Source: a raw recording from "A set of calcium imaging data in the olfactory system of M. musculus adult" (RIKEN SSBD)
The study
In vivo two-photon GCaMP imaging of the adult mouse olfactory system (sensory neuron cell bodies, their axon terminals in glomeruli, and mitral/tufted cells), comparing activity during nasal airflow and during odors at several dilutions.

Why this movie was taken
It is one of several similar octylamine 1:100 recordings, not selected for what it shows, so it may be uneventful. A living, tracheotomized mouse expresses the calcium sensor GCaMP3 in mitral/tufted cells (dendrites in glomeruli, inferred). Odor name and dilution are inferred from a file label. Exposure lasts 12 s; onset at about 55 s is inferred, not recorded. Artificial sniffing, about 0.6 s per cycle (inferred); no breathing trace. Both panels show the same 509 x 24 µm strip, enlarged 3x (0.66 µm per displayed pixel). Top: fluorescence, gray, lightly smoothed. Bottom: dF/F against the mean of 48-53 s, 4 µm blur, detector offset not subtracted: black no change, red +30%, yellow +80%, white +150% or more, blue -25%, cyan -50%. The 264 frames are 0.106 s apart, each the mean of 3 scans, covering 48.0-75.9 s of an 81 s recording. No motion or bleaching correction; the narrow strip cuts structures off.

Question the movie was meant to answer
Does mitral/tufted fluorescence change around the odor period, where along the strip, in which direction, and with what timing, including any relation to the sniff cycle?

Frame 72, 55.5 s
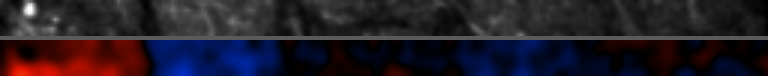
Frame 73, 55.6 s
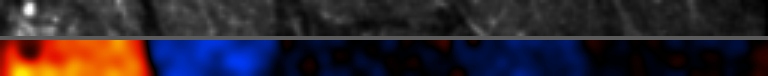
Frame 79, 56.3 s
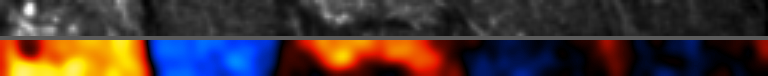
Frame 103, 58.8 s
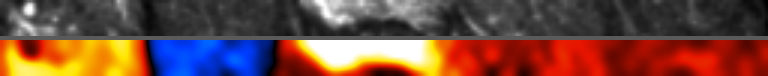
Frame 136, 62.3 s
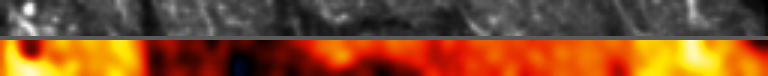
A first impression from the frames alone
Both airflow-paced glomeruli may share one odor sequence: early dip, rise during odor, drop at offset. Seen: the dim pre-odor pulsing territory and the far-strip territory that collapses near 68 s have nearly the same borders, so they are probably one glomerulus; the notes treat them separately. In every sampled view from 55.5 to 56.7 s it lies below its mean, though views near 55.8 and 56.4 s are not sampled here. It then passes zero near 57.5 s and reaches about 50% or more by 65.5 s. The first glomerulus also sinks, recovers above its mean while odor is presumably on, and falls at 67.5-68.2 s. The three strongest odor responders had little sniff rhythm before odor. Inference: airflow sensitivity before odor might predict response type, for example because odor first removes airflow-driven input or engages shared inhibition. With only two such glomeruli in one strip, chance is a serious alternative.

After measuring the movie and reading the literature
One airflow-driven glomerulus is silenced, another barely dips
Two patches of one mouse's olfactory bulb that pulse with air drawn through the nose both rise late during an odor and drop when it stops, in four of four recordings, but only one is clearly silenced when the odor arrives, so a common rule for airflow-sensitive patches is not shown.

What could not be tested comes first. Whether airflow sensitivity predicts an odor response needs many glomeruli, other odors and a blank; only one strip in one mouse, with four repeats of one odor, was available. The cause of the suppression needs recordings of the sensory axons.

In this mouse some glomeruli of the olfactory bulb pulse every 0.6 s before odor, following the artificial sniff. The first reader proposed that two of them share one sequence: early dip, rise, drop at odor end.

The anatomical point mostly holds. The dim territory drawn from its pre-odor rhythm matches the region that collapses at odor end on the right border in four of four trials, and on the left in two; in the others the neighbour also falls.

The bright glomerulus, G2, shows the full sequence in four of four. It loses about 42% of its fluorescence at onset and its rhythm drops to noise. It recovers after 5.4-6.3 s, peaks near +30%, and falls below baseline at offset, with its rhythm 80-90 ms later in the cycle during recovery.

The dim one, G4, fits less well. Its dip averages 7.5%. It is negative in four of four but outside the pre-odor null in two, and in the movie under review it is mid-null; pooled p is 0.025. In its favour, G4's rhythm is reduced below its earlier range in three of four, though it never disappears. G4 then rises from about 2 s until odor ends and falls to a level still above baseline. So the shared part, in four of four, is a late rise and an offset fall.

The rule is not supported. A third pulsing glomerulus, G1, is strongly excited at once in four of four: of three pulsing glomeruli, one is silenced, one dips marginally, one is excited. A weakly pulsing territory also dips beyond its null in one trial. Suppression is also visible only where there is activity to lose (PMC6597857).

Averaging, black level and in-plane motion do not explain G2: both row halves agree, the sign survives all tested offsets, and simulated shifts change it by under 1%. Focus change could not be tested directly and may matter for G4's small dip.

That G2 lost excitatory drive is inference. It fits the nearest paper opened, PMC8059884, where suppressed mitral/tufted calcium nearly always came with reduced glutamate; inhibition from neighbours remains open. The probable source (Iwata and colleagues, 2017) could not be opened, and its file names suggest that these data are plotted there. What is left is a very repeatable example of a known kind of response.

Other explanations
(a) Shared airflow-linked sequence: 0.12. For: both pulse, both lowest early, both fall at offset (4/4); G4 rhythm reduced 3/4; five-territory Spearman -0.9, p = 0.04, using rounded values and near-tied excited territories. Against: of three pulsing glomeruli one (G1) is strongly excited at once in 4/4, one is clearly silenced, one dips marginally.
(b) Interglomerular inhibition of G2: 0.35. For: G2 starts with G1 and recovers as G3 decays. Against: G2 declines again from about 8-12 s while G3 stays low, and falls at offset when G1 and G3 also fall.
(c) G4 dip as baseline wander: 0.4. For: main-movie dip is mid-null, 2/4 not outside null, and the null itself averages -0.015. Against: pooled p = 0.025, rhythm lower in 3/4.
(d) Detectability: suppression is visible only where there is baseline activity, so pulsing and dips would associate anyway (point made for GCaMP6f in PMC6597857). Cannot be excluded.
(e) Motion. In plane: a simulated shift of the measured size changes G2 and G4 by less than 1%, so excluded for both. Focus change was not testable in one plane: below 0.03 for G2 (rhythm lost, sharp borders, neighbours brighten), about 0.1 for the G4 dip.
(f) Light from bright G3/G5 masking a larger G4 dip: possible; left half -0.117, right half -0.065 in cycle 2, and the upper rows dip less than the lower in 4/4.
(g) General airflow drop at onset: 0.03; G1's rhythm grows to 0.35-0.40 in 4/4.

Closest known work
Nearest opened: PMC8059884, glutamate and calcium in mouse M/T dendrites, with suppressive and biphasic odor responses per glomerulus; suppressed calcium nearly always came with suppressed glutamate. Same: signed multi-sniff glomerular dynamics. Differs: in passages read, not sorted by pre-odor airflow rhythm. Left as new: only this example, loss of rhythm with mean in one airflow-paced glomerulus and its return at a later phase.
PMC6597857 (opened): artificial inhalation, M/T imaging, rare odor suppression, clean-air responses. Differs: 0.25 Hz.
PMC11908152 (opened): M/T glomeruli in awake mice, suppressed and non-monotonic with concentration. Differs: concentration, not sniff power.
PMC7335155 (opened): sensory-neuron antagonism; inhibitory responses more easily seen in glomeruli. Differs: input side, mixtures.
Passages, not whole papers, were read. Iwata 2017 and Inagaki 2020 (Cell Rep, odor inhibition of sensory neurons): cited only, not opened.

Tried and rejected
Processing as cause: three-scan averaging and strip averaging cannot create opposite signs in adjacent territories; top and bottom row halves give the same G2 dip (-0.405 to -0.446, 4/4); changing the assumed black level over -5 to +4 units scales G2 from -0.34 to -0.54 and G4 from -0.02 to -0.18, never changing sign. The rendered dF/F panel agrees: G2 100% blue in 4/4; G4 59-92% blue, outside its pre-odor range in only 1/4. The excerpt (48-75.9 s) leaves only about 7 s of baseline, limiting the G4 null, whose pseudo-onsets overlap. No repeated frames, 0.03% saturation.
Rejected as evidence: column-wise correlation -0.57 to -0.59, because columns are not independent; five-territory Spearman; G5 phase, rhythm too weak; G2 offset-drop border, clipped by my search limits. Earlier statement that in-plane shift might contribute to the G4 dip: withdrawn after simulation.
Ten literature searches; two aimed at an airflow-suppression link returned none.

